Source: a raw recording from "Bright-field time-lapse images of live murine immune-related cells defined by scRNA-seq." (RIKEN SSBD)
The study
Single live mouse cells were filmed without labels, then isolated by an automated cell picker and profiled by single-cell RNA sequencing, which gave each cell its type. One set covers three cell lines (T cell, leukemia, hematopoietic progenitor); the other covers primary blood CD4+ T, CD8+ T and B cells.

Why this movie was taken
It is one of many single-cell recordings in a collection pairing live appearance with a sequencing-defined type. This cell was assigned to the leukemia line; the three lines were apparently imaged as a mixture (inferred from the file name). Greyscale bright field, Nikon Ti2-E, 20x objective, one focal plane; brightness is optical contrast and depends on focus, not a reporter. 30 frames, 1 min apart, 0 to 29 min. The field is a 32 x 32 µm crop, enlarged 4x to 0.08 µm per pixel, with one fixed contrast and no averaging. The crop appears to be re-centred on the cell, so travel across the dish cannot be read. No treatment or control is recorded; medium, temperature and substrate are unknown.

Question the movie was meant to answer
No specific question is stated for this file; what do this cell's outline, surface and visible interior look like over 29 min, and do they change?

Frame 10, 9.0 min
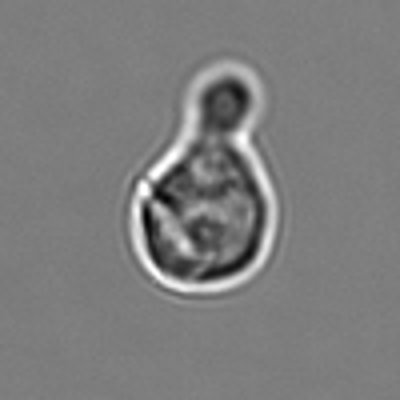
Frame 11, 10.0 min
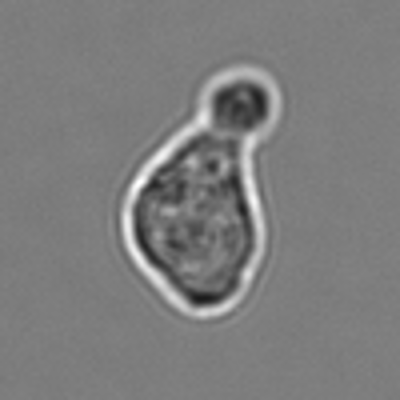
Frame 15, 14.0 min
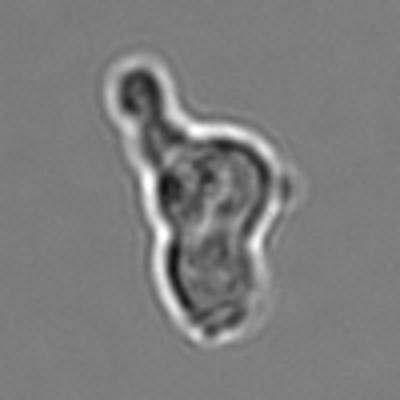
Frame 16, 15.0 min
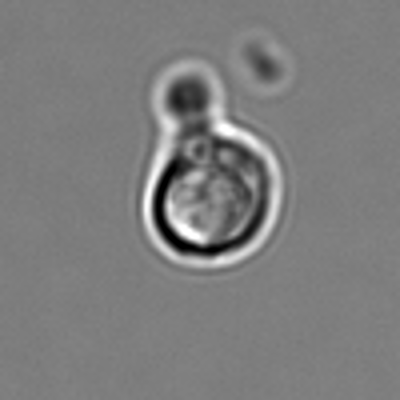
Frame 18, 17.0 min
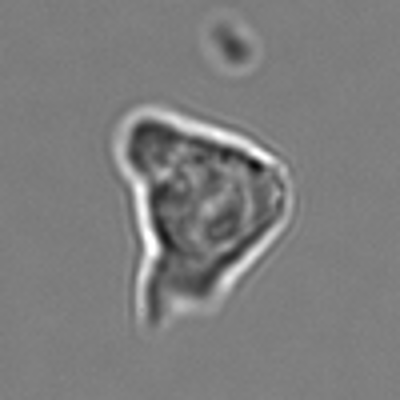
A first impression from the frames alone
The cell may flow through a constriction that stays fixed to the substrate, so each waist becomes the next uropod neck. Seen in the frames: the cell has a mid-body waist as well as a rear neck at 11 and 14 min, and a single clear neck one minute later. By eye, the 14 min waist and the 15 min neck lie within about 1 µm of each other relative to the small body, while the rear tip advances about 12 µm. The 11 min waist and 12 min neck agree within about 2 µm, while the rear advances about 7 µm. The beaded uropod at 12 min could be the old knob plus the rear body squeezed through. Established: stationary constriction rings, through which cytoplasm is pushed, are described in crawling lymphocytes and some tumour cells. Inference: the notes treat neck tightening and stick-slip of the rear separately, and a ring held in place would explain both. It would also explain how a 9 µm wide rear became a 5 µm knob between 4 and 5 min. The alternative is that the waist dissolves and the old neck itself moves about 9 µm.

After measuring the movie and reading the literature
One cell waist matches the next rear neck
In a crawling mouse leukemia cell, one of four visible waists sat where the rear neck was seen a minute later, but the other three missed by about 2 to 3 micrometres, and such matches are no more frequent than ordinary forward steps would give by chance.

Against the claim first: the tests that could be run on whether waists become necks came out null, and the decisive one, tracking a notch every few seconds with a contractility reporter, cannot be run on one-minute bright-field frames.

The question is whether this leukemia cell crawls through a ring held in place on the dish, so that each mid-body waist becomes the next uropod neck. A dish frame was needed. Although crops are re-centred, background texture registers consecutive frames sharply, with median closure error 0.18 um. The small free body agrees to about 0.1 um at 12, 15, 16 and 17 min and keeps its angle. It is stuck to the dish, so the first reader's yardstick was sound, except at 14 min, when it is partly hidden and appears 1.0 um off.

In this frame 1 of 4 waists lies within 1 um of the next neck. The 14 min waist is 0.3 um from the 15 min neck while the rear tip moves 11.2 um. That is one native pixel, and the waist is shallow, so the precision is partly fortuitous. The 11 min waist is deep, but the traced 12 min neck is 3.0 um away (1.7 by eye), although its long narrow tube reaches to 0.6 um. Faint waists at 8 and 20 min miss by 3.2 and 2.2 um. The 5 min neck arose where no waist had been. In the only other polarised cell, the single narrowing misses by 2.0 um; three further movies have no lasting neck.

Necks normally advance about 9 um per minute, and the waists lie 9-12 um ahead of them, so ordinary steps land nearby. Chance values are 0.54, 0.58, 0.04, 0.38 and 0.21, about 0.18 combined by my calculation. The spot of the next neck is no narrower beforehand than other forward spots (P=0.30, n=16; second cell P=0.50, n=17). Necks stayed within 2 um in only 1 of 25 and 1 of 29 intervals.

Could sampling have produced it? Yes: the cell passes about half its length between frames, in one focal plane, with 4x enlargement from 0.32 um pixels. Re-centring could not, because it was undone. Averaging was not applied.

Seen: a moving cell with transient waists and a neck that advances. Untested: any ring, its attachment, and flow through it. Ordinary uropod advance is most likely (about 75%); a fixed ring in a single event remains possible (about 20%). The nearest opened work describes convergent flow in confined tumour cells, without waist-to-neck conversion; the record is silent.

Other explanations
1. Dish-fixed constriction that the cell flows through (about 20%). For: 14->15 min match; 12 min narrow tube reaches to 0.6 um of the 11 min waist; reference body truly fixed. Against: 4 of 5 narrowings miss the next traced neck by 2.0-3.2 um, no prior waist for the 4->5 min neck, no excess over chance. If real it is short-lived: the 12 min neck has moved 4.9 um by 13 min. The 7.0 um move from 15 to 16 min is weak evidence because the 16 min neck was traced on a thin ruffle 0.6 um wide.
2. Drifting body giving a false frame: rejected.
3. Squeezing by the small body: unlikely (<3%); it lies about 7 um from the 15 min neck and the cell necks where no such body is seen.
4. Focus, halo or tracing: the 11 min notches are real outline indentations though the front lobe is defocused; the shallow 14 min waist could be shifted by about 1 um by tracing (inference), which would weaken the best match.

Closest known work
Nearest opened: PMC11142150 (passages), flow model that uses confined Walker carcinoma cells with a mid-cell convergence zone and the cell body moving at 7.9 um/min. Same: similar speed and convergent flow. Differs: confined, fluorescent myosin, no waist-to-neck conversion; the passages say the convergence zone moves with the crawling cell.
PMC9614430 (opened, passages): review with theory of peristaltic surface-wave migration and pinched cortex. Differs: theory only.
PMC12148041 (opened, passages): Drosophila fat body cells driven by actomyosin waves that compress the cell and travel to the rear. Same: constriction travelling rearward in the cell. Differs: in vivo swimming, no uropod neck.
PMC7499394 (lymphocyte swimming): could not be opened. PMC3212573 (Dictyostelium protrusions): search abstract only.
Stationary constriction rings in crawling lymphocytes are a memory of older literature; five searches did not find an open paper, so not verified. What is left as new: at most one 1-min event in one unlabelled cell, plus dish-frame recovery from the crops as a method.

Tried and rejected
Tests needed: (a) is the body fixed? run, passed. (b) Do waists predict necks above chance? run, came out against. (c) Is a neck fixed for longer than one interval? run, came out against. (d) Does it repeat in another cell? run in the one testable cell, no. (e) Continuous tracking of the notch at seconds resolution, and (f) myosin/F-actin imaging or inhibition: cannot be run on these data.
Two earlier outline methods missed obvious necks and were replaced; the final inner-edge outline with width-curvature finds necks in 27 of 30 frames of this movie and all 30 of plate3_5, but some traces (frame 17, thin front structures) are wrong or uncertain. Touching debris was cut by hand in frames 13 and 15, and frame 13's front was cropped. The idea that a waist marks the previous frame's leading edge: it lies 3.8-4.4 um from that frame's front tip, not supported. The last two literature searches were refused.

